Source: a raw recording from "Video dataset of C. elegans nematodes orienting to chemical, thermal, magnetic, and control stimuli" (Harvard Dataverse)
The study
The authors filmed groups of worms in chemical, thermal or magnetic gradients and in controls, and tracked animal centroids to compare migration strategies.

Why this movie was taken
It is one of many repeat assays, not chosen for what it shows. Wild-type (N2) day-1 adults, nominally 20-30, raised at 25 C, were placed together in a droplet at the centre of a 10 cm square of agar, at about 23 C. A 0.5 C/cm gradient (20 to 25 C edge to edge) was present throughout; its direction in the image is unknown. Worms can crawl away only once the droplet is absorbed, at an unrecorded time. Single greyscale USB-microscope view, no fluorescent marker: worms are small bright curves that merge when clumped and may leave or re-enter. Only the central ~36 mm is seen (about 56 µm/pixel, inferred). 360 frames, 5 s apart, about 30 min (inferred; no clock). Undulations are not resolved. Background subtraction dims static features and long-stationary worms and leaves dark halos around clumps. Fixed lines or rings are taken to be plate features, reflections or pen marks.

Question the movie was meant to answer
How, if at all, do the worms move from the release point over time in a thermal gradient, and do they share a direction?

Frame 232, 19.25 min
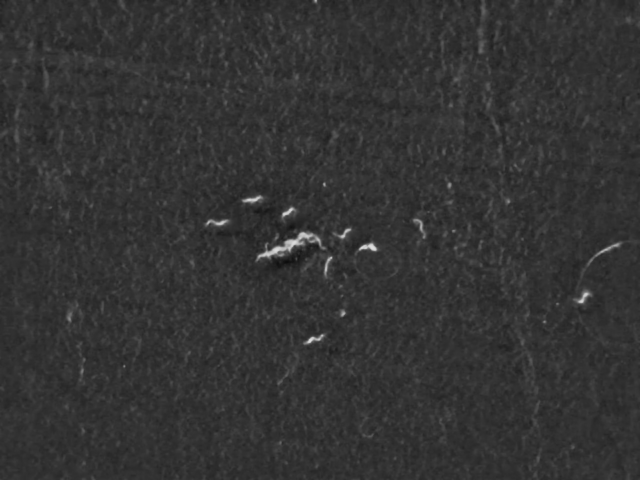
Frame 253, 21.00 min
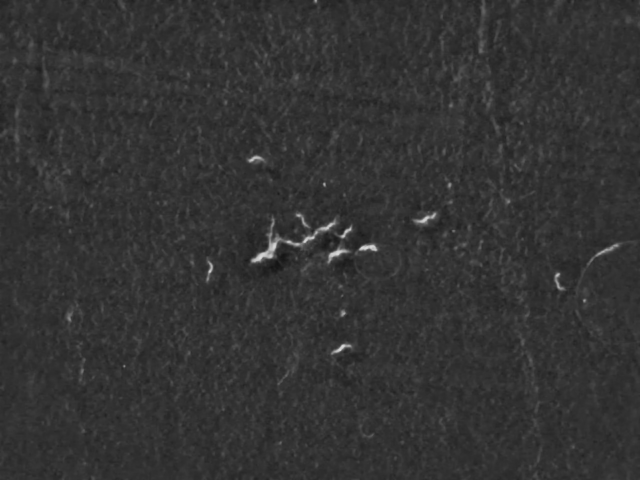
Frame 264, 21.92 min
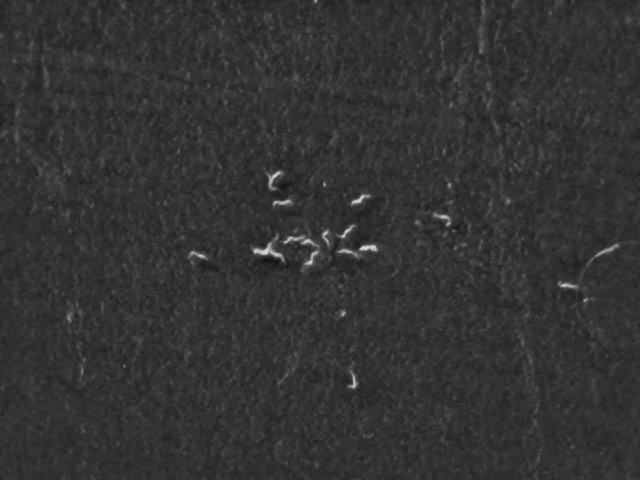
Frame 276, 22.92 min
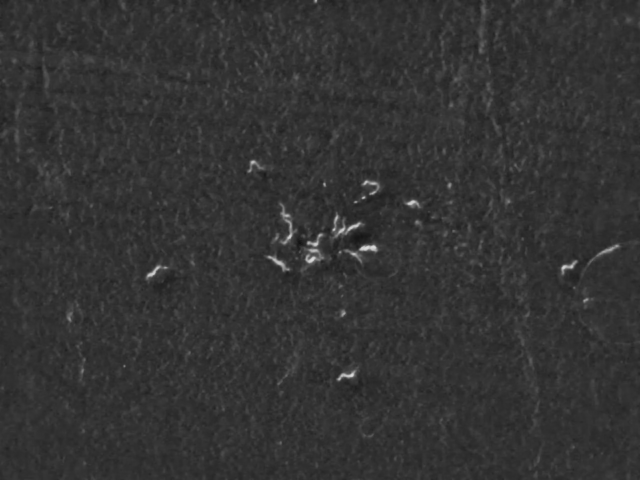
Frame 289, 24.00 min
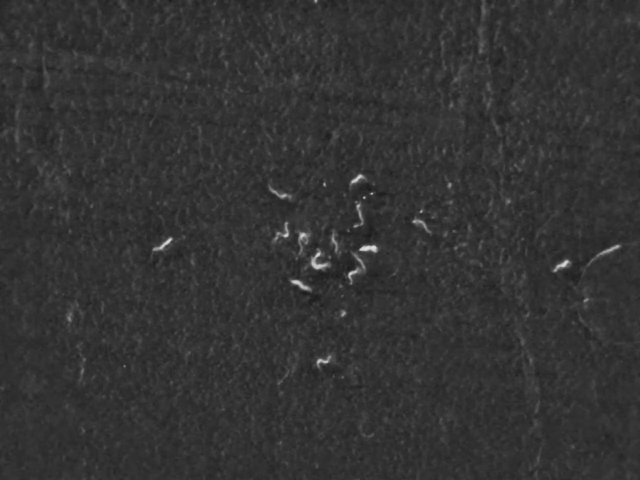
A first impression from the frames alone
Evenly spaced body-bend marks appear only in the last third, around the time the clump dissolves. Frames: no dotted trail follows earlier travellers (outward run at 0.58-0.83 min, outward crawl near 6-7 min, run near 16 min). From about 19 min, and clearly from 22.9 min, worms leave rows of spots about one body wave apart, the straightest at 25.25-27.34 min. The clump comes apart from 21.34 min. Inference: the agar film may have dried past a point where bends dent or dewet the surface and capillary bundling fails. One physical change could then explain the trails, the clump breakup and slow late crawling. Caveat: background subtraction dims static marks, so fading alone does not exclude eggs, contrary to the stronger wording in my notes.

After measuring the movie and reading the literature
A few worm tracks glint as dots
In one of six films opened, about three worms left rows of small bright dots in the last third, and these are best read as light glinting off shallow tracks in wet agar, but counted worm by worm the late timing is not statistically secure.

The claim needs four tests. Late onset counted per worm came out unproven. Repetition in other movies failed, 0 of 5. Dot position against body angle gave modest support, p = 0.033. Agar wetness and egg inspection cannot be tested with these files.

What is seen: behind about three worms, bright dots appear one after another and stay put as the worm moves off. After correcting a 4 px jump at frame 202, 19 of 21 retained spots start at frame 240 or later, in about 121 of 297 mm of crawling. But spots share worms. Per track, 2 of 42 early and 6 of 31 late own a spot (p = 0.065), and most late travellers leave none detectable. Isolated dots also exist from about 9 and 14 minutes, and spacing varies from 8 to 16 px. 'Only' and 'evenly' are therefore too strong.

What the dots are is inferred. Worms crawling on agar are pressed into a shallow channel by surface tension (PMC2430527). Side lighting here makes bodies tilted slightly up-right about twice as bright as vertical ones. Seven dots on one path lie where the worm held brighter angles than at random points of that path (89.9 versus 80.0). Ten of 22 late spots lose over 40% of contrast, as a relaxing or drying groove would, but six barely fade and one static speck fell 19%. Eggs remain a real rival, especially for spots that last; egg-laying circuits act in phase with body bends (PMC5142809).

Could processing have made it? The filter cannot place dots in sequence behind a worm, and a fixed background cannot hide brief early dots: two chosen early runs left nothing while the late trail showed clearly. The frame-202 jump or a lighting change could have altered visibility. Dropping four spots was my judgement, and the automatic track test misses dots plain to the eye.

The wider idea, that one drying step causes trails, clump breakup and slowing, is not supported beyond coincidence. The clump first shrinks below its earlier range at frames 211-240, near the rise in dots, but clumps in two other thermal movies loosen without dotted rows. Late crawling is slower than at 15-20 minutes, yet not slower than at the start.

The record does not mention trails; the preprint was not available. I judge this a minor, probably optical, trace of ordinary crawling, from about three worms in one movie.

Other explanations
1) Eggs, perhaps laid in phase with body bends (about 0.25; more for the non-fading spots). For: egg-laying circuit activity is phased with body bends and locomotion slows at egg release (PMC5142809); 6 of 22 late spots keep >=0.90 of their contrast; few worms account for the rows. Against: 10 of 22 lose over 40%; the body-angle match. Needs high magnification; cannot be run.
2) Droplets left at bends that evaporate (about 0.1): fits fading, predicts no angle dependence; not separable from a wet groove edge.
3) Processing (<0.05 as sole cause): a fixed background cannot make dots appear in sequence behind a worm. The jump at frame 202 and any lighting change are live confounds for the late rise.
4) One physical change causing trails, clump breakup and slowing (about 0.1). For: the largest component first falls below its earlier range (462-599 px) at frames 211-240 (437, then 362, 283), close to the rise in spots, so coincidence in this movie is real. Against: clumps loosen in LINTTX_10 (517 to 266 px) and LINTTX_6 (428 to 143 px) without dotted rows. Slowing is unclear: 90th-percentile rate is 25-37 um/s in frames 1-180, 43-49 in 181-240, 34-40 after, so late crawling is below the mid-movie peak but not below the start.
5) Chance: a few dot-leaving worms happened to travel late (about 0.3 for the timing); the per-worm tests do not exclude it.

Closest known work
Nearest: PMC2430527 (opened): on agar, surface tension of a thin water layer presses the worm down and forms a shallow channel; body segments follow one another in a sinusoidal pattern. Same: the channel. Left as new: only that parts of such a track may glint as dots and fade over minutes, in one movie; a minor imaging detail.
PMC5142809 (opened): egg-laying circuit phased with body bends, locomotion slowing at egg release. Same: a route to bend-spaced spots. Differs: no fading rows in the passages read.
PMC4277086 (opened): crawling and swimming kinematics; nothing on trails in the passages read.
PMC12757804 (not opened): material from starved worms over days; different.

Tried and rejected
Late onset per worm: tested twice, not significant. Slow speed as the cause: not supported by matched-speed counts, so my earlier comparison of one fast and one slow worm is withdrawn. My earlier statements that specks held within 15%, that the clump shrank before the dots, and that late crawling does not slow were too strong and are narrowed. Background subtraction as the sole cause of fading: unlikely. Early LINTTX_10 and LINTTX_6 frames were skipped for unsteady registration; grid movies track poorly. A check failed and was rerun as a check.

